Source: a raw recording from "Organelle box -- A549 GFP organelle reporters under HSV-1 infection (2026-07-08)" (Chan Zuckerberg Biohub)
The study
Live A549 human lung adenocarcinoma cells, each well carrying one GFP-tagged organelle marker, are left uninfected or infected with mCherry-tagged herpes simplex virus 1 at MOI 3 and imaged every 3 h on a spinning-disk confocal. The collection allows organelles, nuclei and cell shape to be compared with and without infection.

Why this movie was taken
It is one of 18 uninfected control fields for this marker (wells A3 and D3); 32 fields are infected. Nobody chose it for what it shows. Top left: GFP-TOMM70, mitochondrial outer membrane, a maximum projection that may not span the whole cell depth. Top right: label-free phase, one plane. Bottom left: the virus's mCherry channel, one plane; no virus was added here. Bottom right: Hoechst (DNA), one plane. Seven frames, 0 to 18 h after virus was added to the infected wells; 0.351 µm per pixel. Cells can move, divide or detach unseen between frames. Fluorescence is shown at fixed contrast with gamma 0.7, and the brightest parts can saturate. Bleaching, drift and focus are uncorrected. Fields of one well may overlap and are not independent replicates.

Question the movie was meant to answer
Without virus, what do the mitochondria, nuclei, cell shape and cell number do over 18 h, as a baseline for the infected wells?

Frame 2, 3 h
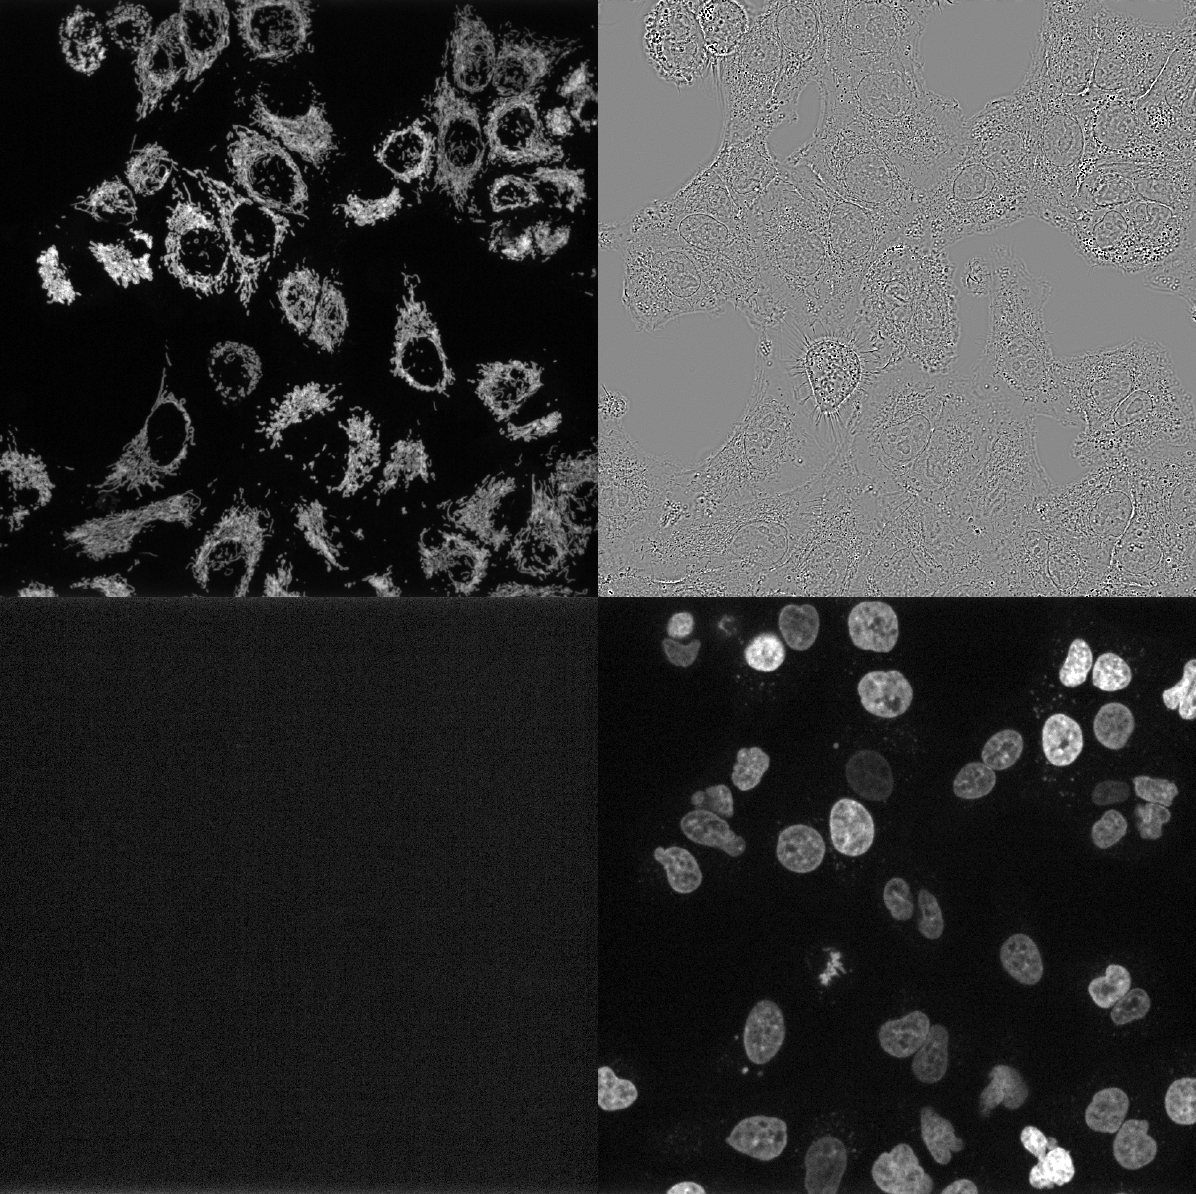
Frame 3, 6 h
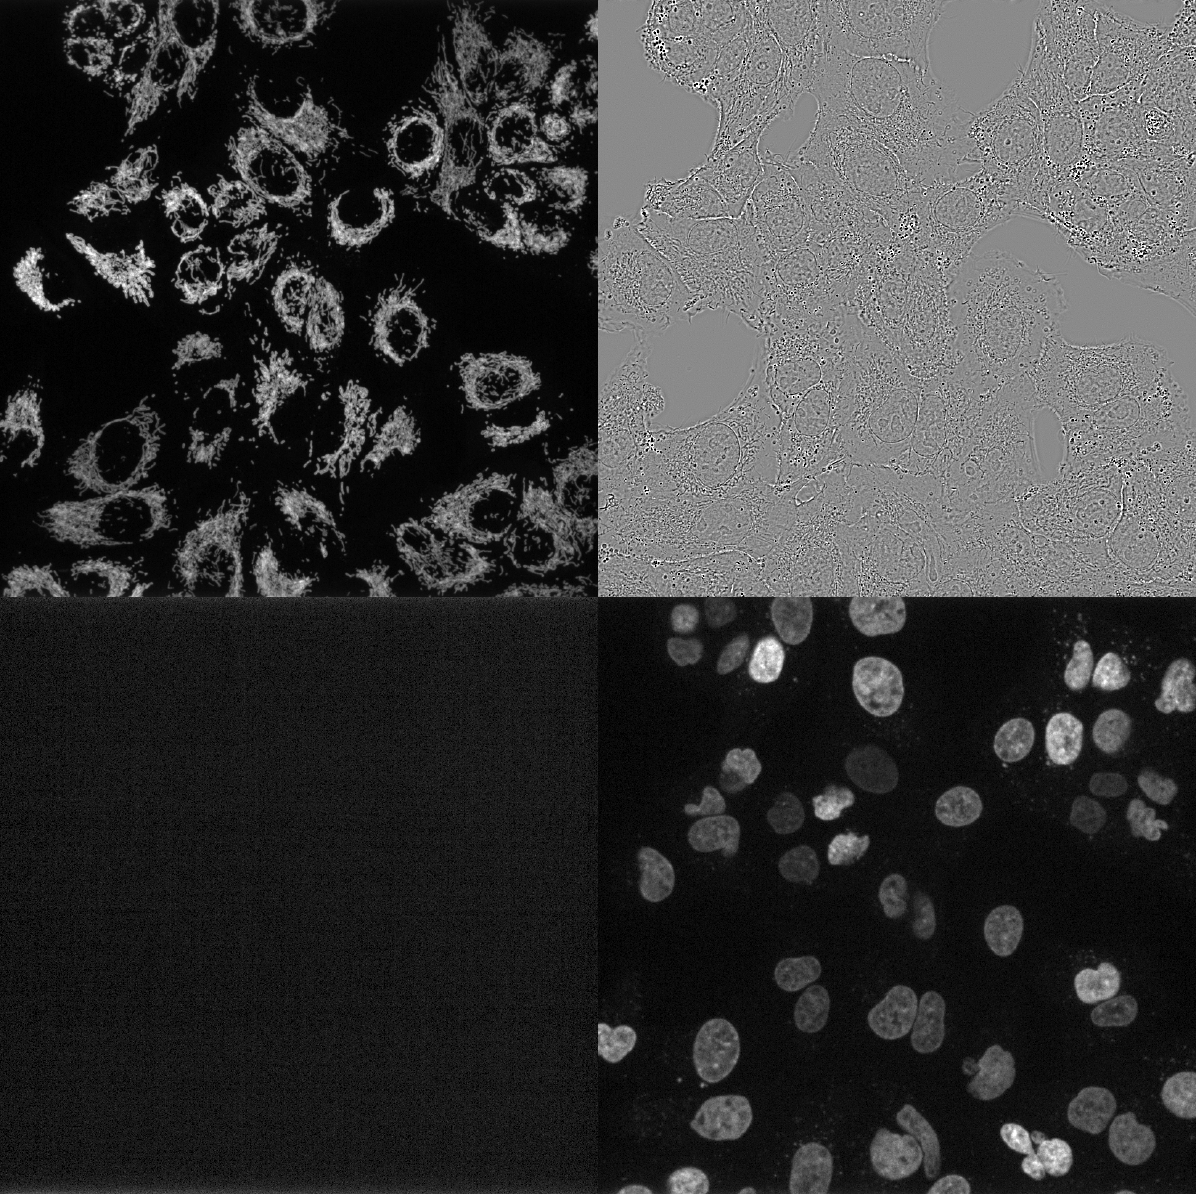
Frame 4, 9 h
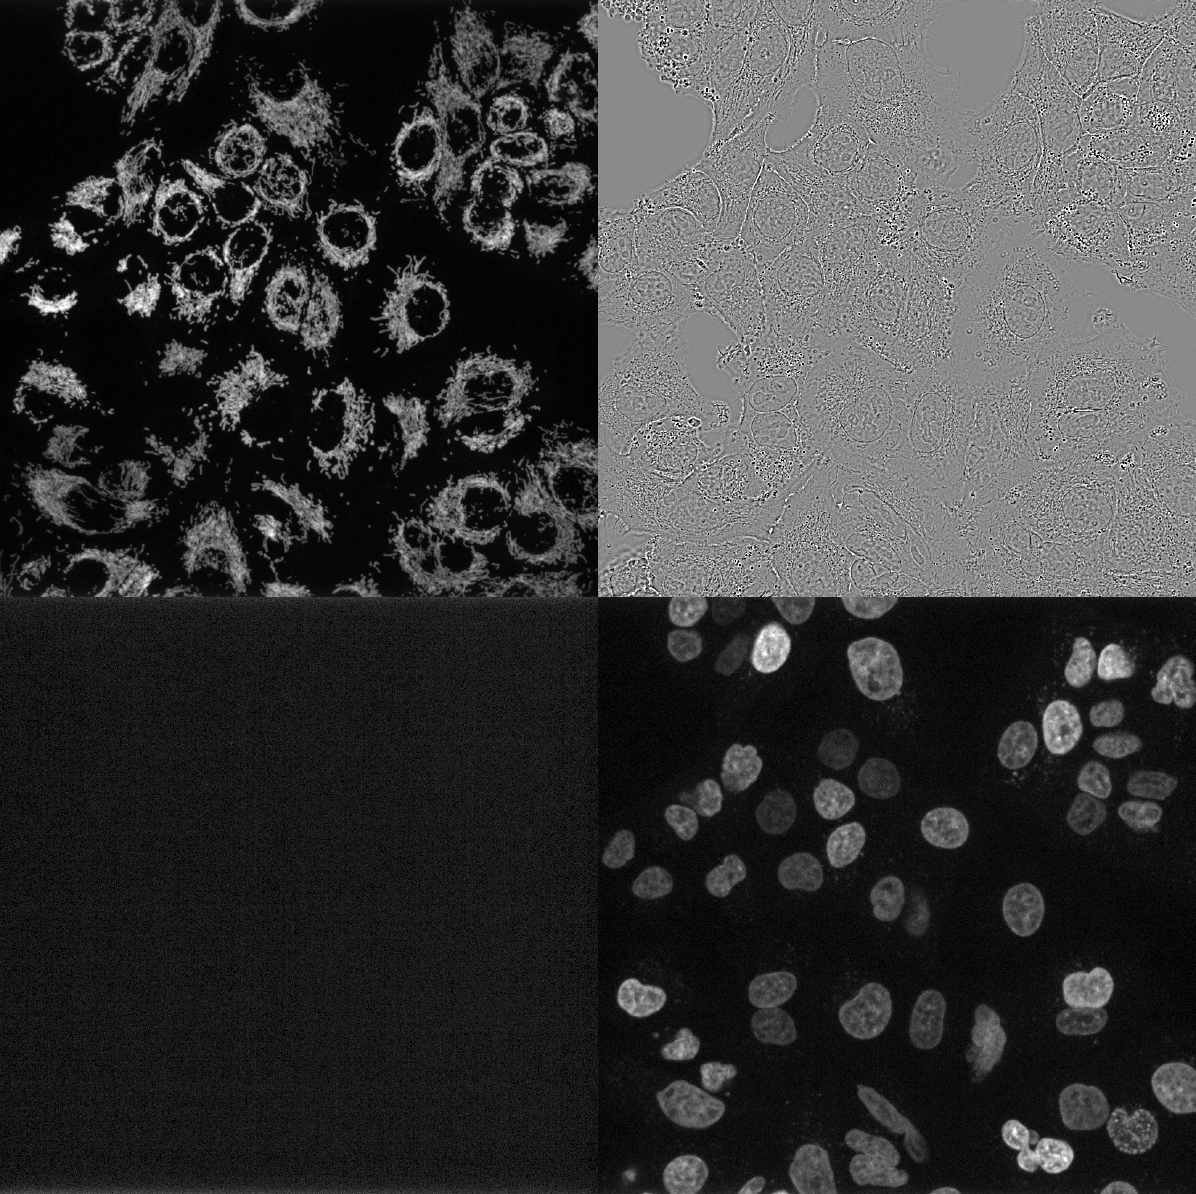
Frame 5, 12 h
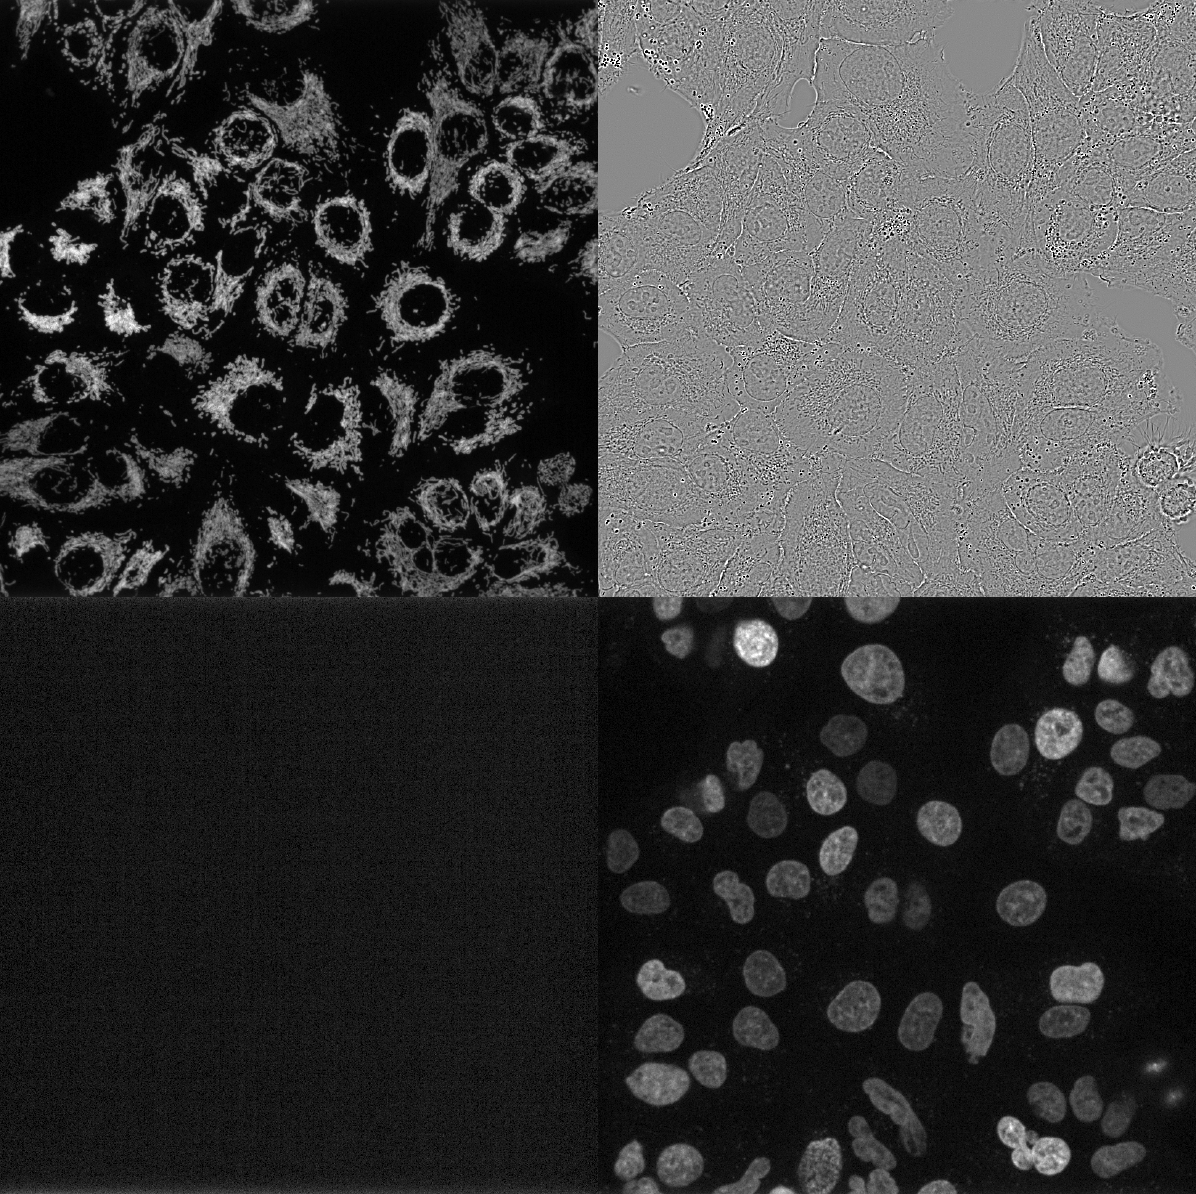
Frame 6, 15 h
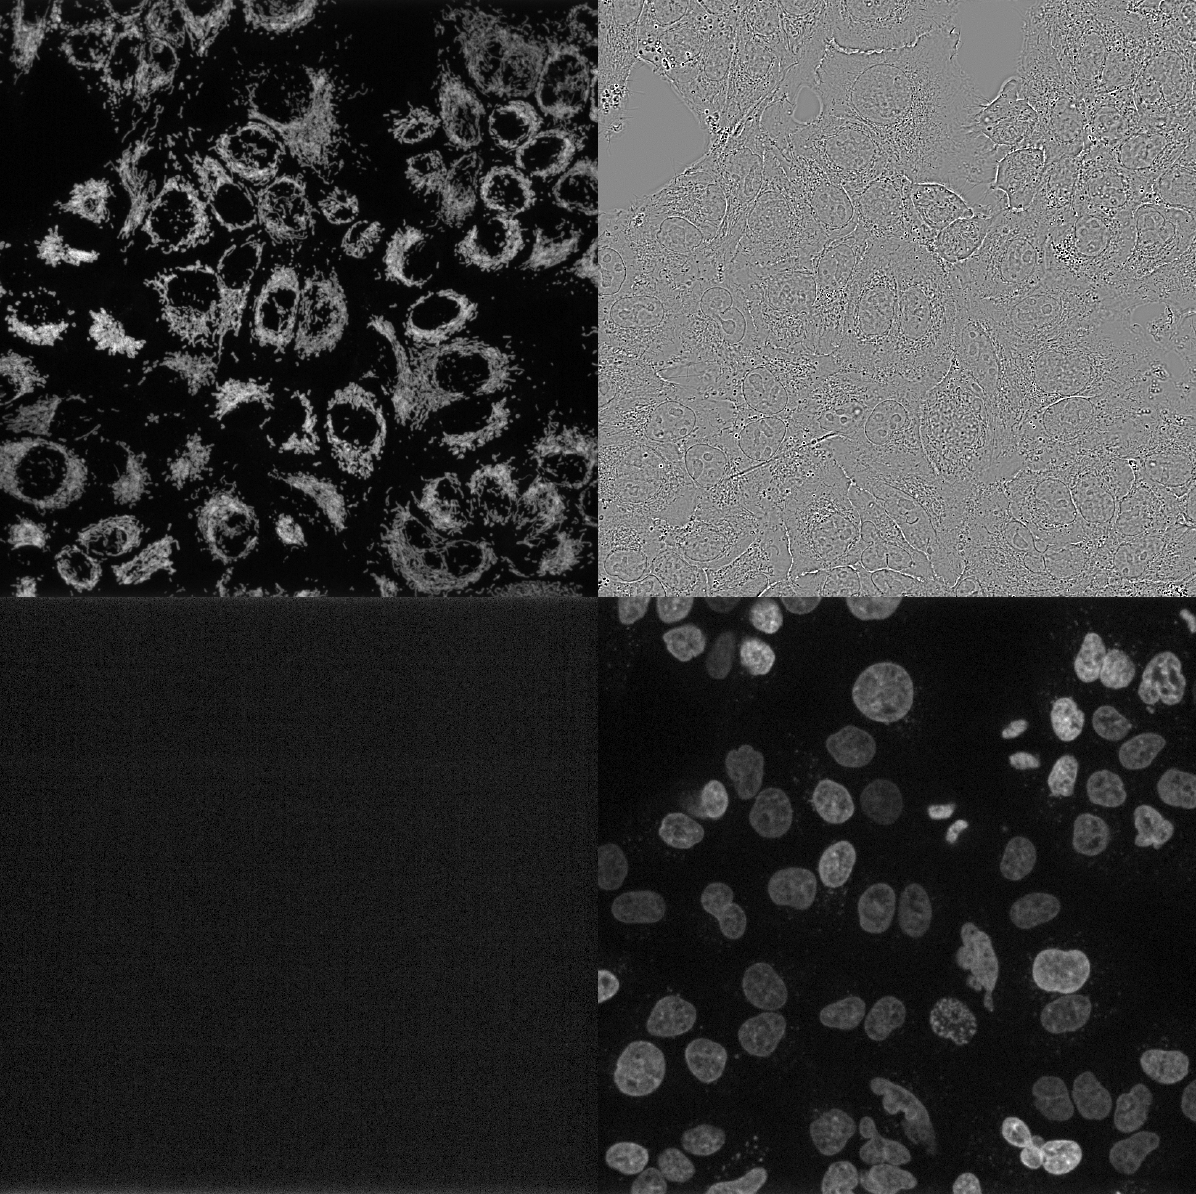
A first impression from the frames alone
A very bright multilobed nucleus persists while its neighbours apparently divide. Seen: from 3 to 18 h the nucleus keeps linked lobes and stays among the brightest, at roughly four to six times the median Hoechst signal by the earlier measurement. Its cell stays flat with an extended TOMM70 network, and the mitochondrial territory there shows several nucleus-sized voids. Two adjacent cells probably divide between 9 and 12 h. Known: failed chromosome segregation or cytokinesis can leave multilobed polyploid nuclei, and p53-competent cells such as A549 can then arrest. Inference: this may be a viable, non-dividing polyploid cell with an ordinary-looking mitochondrial network. The infected wells need it as a baseline because virus-altered nuclei could be confused with it. DNA content and arrest are not shown.

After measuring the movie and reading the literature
A bright, lobed nucleus stays undivided for hours
In an uninfected culture, one living lung-cancer cell keeps a very bright, three-lobed nucleus for at least 15 hours while two neighbours divide; whether it holds extra DNA or simply more dye cannot be settled from one optical slice, and nothing shows that it has stopped cycling.

What cannot be tested comes first: DNA content over depth, nuclear envelope continuity, arrest and origin are all out of reach of one Hoechst slice every 3 h for 18 h. This is also a single cell.

What is seen is clear. One uninfected cell near the lower edge carries a very bright nucleus with three lobes and a dimmer small body by the neck, from 3 to 18 h. A pair of saturated bodies cut by the edge at 0 h is probably the same nucleus. Two neighbours, one in prophase at 9 h, become four nuclei by 12 h. The lobed cell stays flat, and its mitochondrial voids match the lobes.

The lobes probably share one cell: their mean Hoechst differs by at most about 20% from 6 h, while nuclei in these fields span four- to seven-fold. One neck is filled with DNA signal. The other contact is brighter than either lobe and followed by a mitochondrial strand, so touching nuclei or overlap remain possible; the mitochondrial image is a projection, so the strand's depth is unknown.

Brightness gives mixed evidence. The section area (1,980-2,251 px) matches neighbours at 9 h (about 2,170 px), yet the mean is three to four times theirs. Mean brightness was uncorrelated with area in six of eight frame tests on convex control nuclei, and A549 Hoechst staining depends on ABCG2 (PMC5113006). Those favour dye differences. Against that, the object has the highest integrated signal in its field at five of five frames, and only 4 of 205 convex nucleus-detections in control fields reach 3.5 times the median. Extra DNA is possible, at about 45%.

Arrest is not supported. Object counts rise by only a quarter to three fifths in the other controls, so not dividing in 18 h is common. Two of two very bright nuclei in another field of this well divide by 9 h. One dim three-lobed nucleus in D3 is followed by a rounded cell and two smooth nuclei, a probable division.

No other opened movie (0 of 5) shows a bright, three-lobed nucleus persisting undivided, but lobed nuclei occur in three of three other controls. As a baseline for infection the point is modest: in both infected fields many nuclei gain rimmed, hollow chromatin by 12 h, which this one lacks.

No paper accompanies the record. Staurosporine-treated A549 cells with several nuclei are the nearest known case (PMC6199859); deformed nuclei after mitotic slippage (PMC13672370) and spontaneous giant cells (PMC5923373) are also known. What remains is one untreated example of a familiar kind.

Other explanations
1. Polyploid cell: about 45%. For: lobes, highest integrated signal in the field. Against: section area equals, not exceeds, that of a neighbour nearing division; one plane cannot give DNA content.
2. Polyploid AND arrested: about 15%. For: no division in 18 h. Against: undivided cells are common (object counts 30 to 44, 31 to 38, 27 to 43 in other controls; net of movement in and out); 1 three-lobed nucleus (D_3_1) probably divided; 2 of 2 bright nuclei in A_3_8 divided.
3. Two or three overlapping cells, e.g. bright sisters: about 20%. For: TOMM70 strand and added brightness at one interface, phase lines near the notch; sisters share dye level in A_3_8. Against: DNA-filled neck, shared mitochondrial territory.
4. Ordinary long G2 or quiescent cell with a deformed nucleus: about 30% (overlaps with the best explanation). For: area match. Against: integrated signal unusually high.
5. Dying or condensed nucleus: under 5%. Against: flat cell, extended mitochondria, stable texture.
6. Display or projection artefact: under 3% for lobes and brightness after 6 h. Hoechst is a single slice, not a projection, with almost no clipping; but a single slice can hide links or depth, and the TOMM70 maximum projection could place a strand above or below the nucleus at the interface. Three-hour sampling could miss a short mitotic episode, though not a completed division with two separate daughters.

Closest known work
NEAREST, PMC6199859 (opened, passages): A549 made polyploid and polynucleated by staurosporine, flat, resting, reversible. Same line and similar nuclei; differs in being drug-induced and far larger, and polynucleated giant cells were reported in treated but not untreated DAPI micrographs. What is left as new is one untreated example filmed with TOMM70, of unknown ploidy.
PMC13672370 (opened, passages): mitotic slippage, but not cytokinesis failure or endoreplication, gives tetraploid cells with deformed nuclei. Same kind of shape; here origin and ploidy are unknown.
PMC5923373 (opened, passages): spontaneous giant cells in tumour lines that stop or slow; other lines, with elevated genome content.
PMC5113006 (opened, passages): A549 Hoechst staining depends on ABCG2 transport and DNA content; does not image such nuclei.
PMC5287111 (abstract only): cytokinesis failure can trigger p53/p21 arrest; not tested here.

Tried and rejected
Saturation as the cause: rejected from 6 h.
Dye alone, with no DNA excess: not rejected, but weakened by the integrated rank.
Brightness as a mark of arrest: rejected as a rule by 2 of 2 nuclei in A_3_8. They total 2,079 at 3 h, about 1,040 each or 5 x that frame's median (4 x the 6 h median), and give four nuclei by 9 h. CORRECTION: my first draft compared their 3 h mean (0.53) with this object's 6 h mean (0.54). At 3 h this object is brighter (0.79, clipped), so they are very bright but not equal.
Lobing as a mark of arrest: weakened by 1 of 1 cell followed in D_3_1: three-lobed at 0-9 h, round in phase at 12 h, with two smooth nuclei nearby at 15 h. The rounding is seen; identity of the daughters is inferred, and that nucleus was dim.
Confusion with infection: in 2 of 2 infected fields many nuclei have rimmed, hollow chromatin by 12 h, which this nucleus lacks; judged by eye. Some infected nuclei are also lobed or linked, so shape alone could confuse.
Automatic lobed-object counts mix touching with lobed nuclei and were not used as a frequency.

